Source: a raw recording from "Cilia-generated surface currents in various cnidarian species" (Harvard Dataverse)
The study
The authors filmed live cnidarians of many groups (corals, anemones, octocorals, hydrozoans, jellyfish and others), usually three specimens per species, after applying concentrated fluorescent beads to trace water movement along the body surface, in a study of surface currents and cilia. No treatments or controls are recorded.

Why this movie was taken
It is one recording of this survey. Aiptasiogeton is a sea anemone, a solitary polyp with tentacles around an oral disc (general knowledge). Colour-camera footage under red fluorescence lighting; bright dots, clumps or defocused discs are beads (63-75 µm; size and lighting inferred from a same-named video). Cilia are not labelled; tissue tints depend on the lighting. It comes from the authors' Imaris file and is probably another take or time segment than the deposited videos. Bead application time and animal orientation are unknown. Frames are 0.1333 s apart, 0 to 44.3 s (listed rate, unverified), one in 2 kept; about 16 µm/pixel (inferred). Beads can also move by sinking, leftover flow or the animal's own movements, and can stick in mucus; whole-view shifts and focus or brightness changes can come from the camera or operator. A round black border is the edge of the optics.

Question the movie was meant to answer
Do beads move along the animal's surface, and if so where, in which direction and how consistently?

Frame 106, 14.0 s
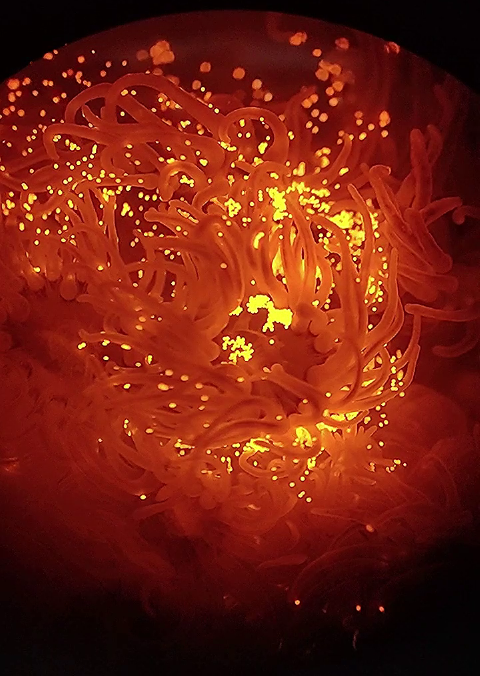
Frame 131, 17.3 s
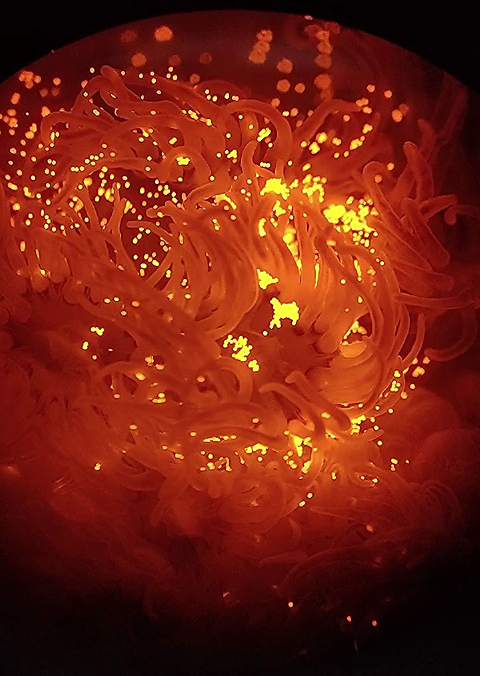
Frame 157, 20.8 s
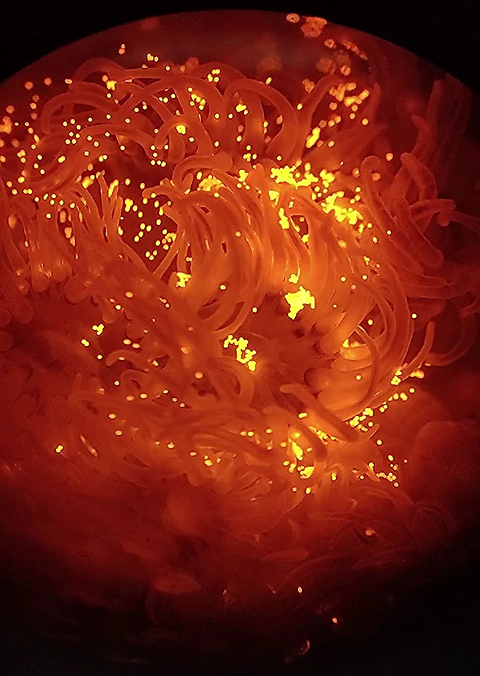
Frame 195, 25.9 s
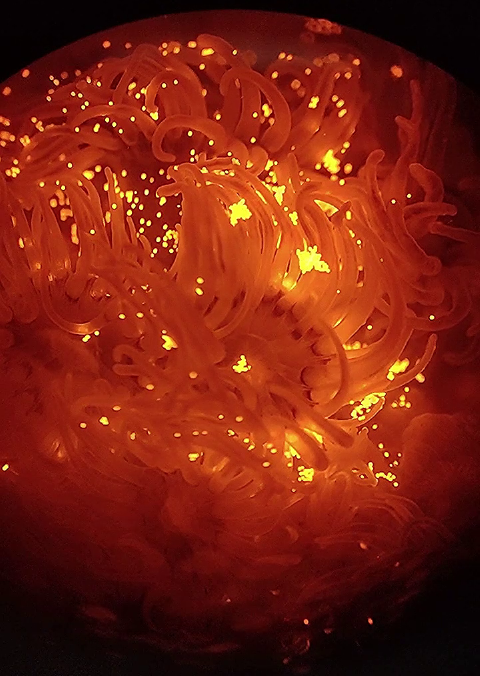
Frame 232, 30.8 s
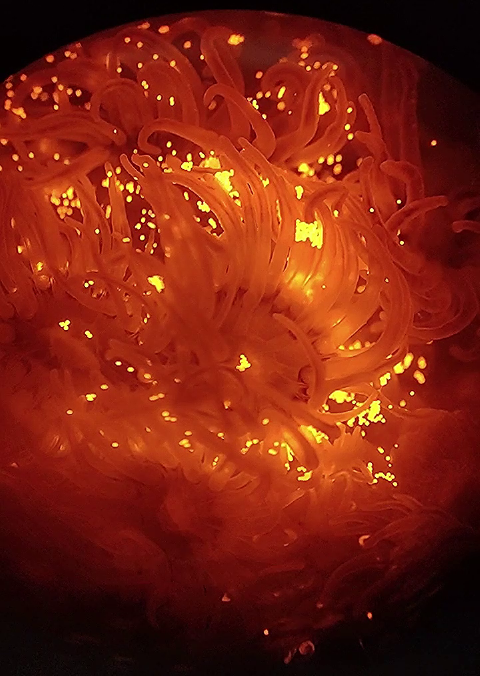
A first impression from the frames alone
A cohesive bead clump travels outward from the disc onto the tentacles while beads near the disc's middle stay put. Seen: the larger clump keeps its identity, sheds lobes and moves from the disc across the tentacle bases by about 30 s, while the smaller disc clump stays almost fixed, so a whole-view shift does not explain it. Established: anemones can use cilia and mucus for feeding or for cleaning. Inference: this looks like outward cleaning of inedible particles, possibly continuing from disc to tentacles. All followed loads on this disc head the same way, so a tilted disc or slow tentacle movement remains a serious alternative.

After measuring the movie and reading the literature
Anemone's disc sheds bead clumps onto its tentacles
In three small sea anemones, 10 of 12 bead clumps followed by eye slid outward from the mouth disc toward or along the tentacles, mostly over nearly still tissue, while two groups close to the mouth moved toward it; whether cilia or a downhill slope moved them was not tested.

What could not be tested comes first: there is no reversed tilt, no relaxed or dead animal and no view of cilia, so the cause of the movement is inferred.

What is seen. Live Aiptasiogeton were dusted with 63-75 um beads, which gathered into clumps. In the main movie the larger clump idles on the far half of the disc, sheds a lobe, slides over the disc edge and moves along the tentacle curtain, speeding up from about 2 to 9.5 px/s. With beads masked, nearby tissue moves 0-1 px per step during the crossing while the clump moves 5-12; over f131-239 the clump goes (+24,-85) px and the tissue (+2,-19). The optics rim is still. So the clump slips over the animal.

I followed 12 loads by eye in three specimens: 10 moved outward, 2 mouthward. In the main movie 4 of 5 went outward, in specimen 1 4 of 4, in specimen 2 2 of 3. One outward load moved only 7 px before it was hidden, and one owed half its path to tissue movement. Both mouthward groups ended beside the mouth. The first reader's 'beads near the middle stay put' is thus partly right: a core stays, but the central clump also loses and gains pieces. The second take of specimen 3 is not a clear repeat.

Reading. Ciliary, mucus-aided surface transport fits best: slip over still tissue in three animals, diverging paths in specimen 1, a residue at the mouth, and a clump that comes to rest on the curtain. Tilt remains the serious rival. In each specimen most loads leave on the side opposite the tentacles that overlap the disc, which is probably downhill, and the beads' allowed sinking rate covers the clump's speed. Counts of all moving beads are uneven and sometimes not outward.

Source. PMC13111671 (opened) reports stellar currents in this genus and both directions in such polyps, yet its Fig. 7 caption files Aiptasiogeton under currents primarily or exclusively toward the mouth, and Exaiptasia under outward. I could not see the figure or tracks. Clumps are not water, single beads elsewhere may run mouthward, and our two inward groups lay near the mouth, so this is a discrepancy to check, not an error shown. Removing inedible particles outward is a known kind of behaviour; what is left as new is seeing it, in these three animals, in a species filed as mouthward.

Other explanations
1. Gravity on a tilted or domed animal, 0.27. For: tentacles that overlap the disc (nearer the camera, probably higher) lie at the bottom in the main movie and at the top in specimens 1 and 2, and most loads leave on the opposite side each time; bead sinking limit under 1 cm/min (about 167 um/s) covers 150 um/s, and clumps should sink faster than single beads (general physics). Against: diverging paths, though a domed margin could give them; beads left at the mouth; the clump resting on the curtain. The two mouthward groups do not decide it: one moved the same image direction as the main clump, and one moved the way the other specimen 2 loads did.
2. Residual pipetting flow, 0.10. For: beads in the main movie drift up/up-left at about 3 px/s. Against: the clump speeds up to 9.5 px/s at 20-26 s; imaging began after settling.
3. Tissue movement carrying the loads, 0.05. Against: tissue is about a fifth of the clump's path and near zero at the crossing. It does explain about half of one specimen 1 load.
4. View shift, focus or processing, under 0.03.

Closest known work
Nearest, and the only paper opened: PMC13111671 (source). Same: genus, beads, setup; stellar currents with both directions; outward-dominant flow in Exaiptasia, Zoanthus, Ricordea and Fungia. Differs: Aiptasiogeton is classed as primarily or exclusively mouthward. Left as new: mostly outward slip of aggregated beads over tissue in that species, with a residue at the mouth.
Seen only as abstract openings in search results: PMC13319206 (ciliary flow in black corals), PMC7200650 (ciliary vortices on Porites), PMC11816139 (Exaiptasia consuming plastic pieces); none, as far as shown, describes clump removal from an anemone disc.
The source's introduction cites Yonge 1928-29 and Lewis and Price for cleansing and away-from-mouth currents in corals (not opened). Outward ciliary cleaning in anemones is recalled textbook knowledge, not checked.

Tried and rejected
Camera shift: rejected. Tissue carriage: rejected for the crossing; an unmasked patch at f132 was dragged by beads (correlation 0.5) and discarded. First tracking seeds hit the wrong object, corrected in a check. Projection, averaging or excerpting: the frames are single camera views, not projections or averages, and no repeated frames were found; keeping one frame in 2 cannot create steps of 1 px per frame in a connected object. A 2D view of a tilted disc does distort distances and directions, and the excerpts may miss earlier or later mouthward phases.
All-bead radial statistics, including those against: main movie outward 62-72% of moving beads until f232, but 41% at mid radius after f232, and uneven by sector (f106-232: up 0.91, left 0.74, right 0.56, down 0.39); specimen 1 only 49% at outer radius f60-130; specimen 2 43-48% beyond the inner disc f110-180; other specimen 3 take 23-24% late, which is a uniform downward shift of about 6 px/s. Drift, tentacle motion and highlights are mixed in, so not used as proof of a radial pattern. A mouthward phase in the first seconds was looked for and not seen. The mouth residue's shrinkage is not shown to be swallowing.

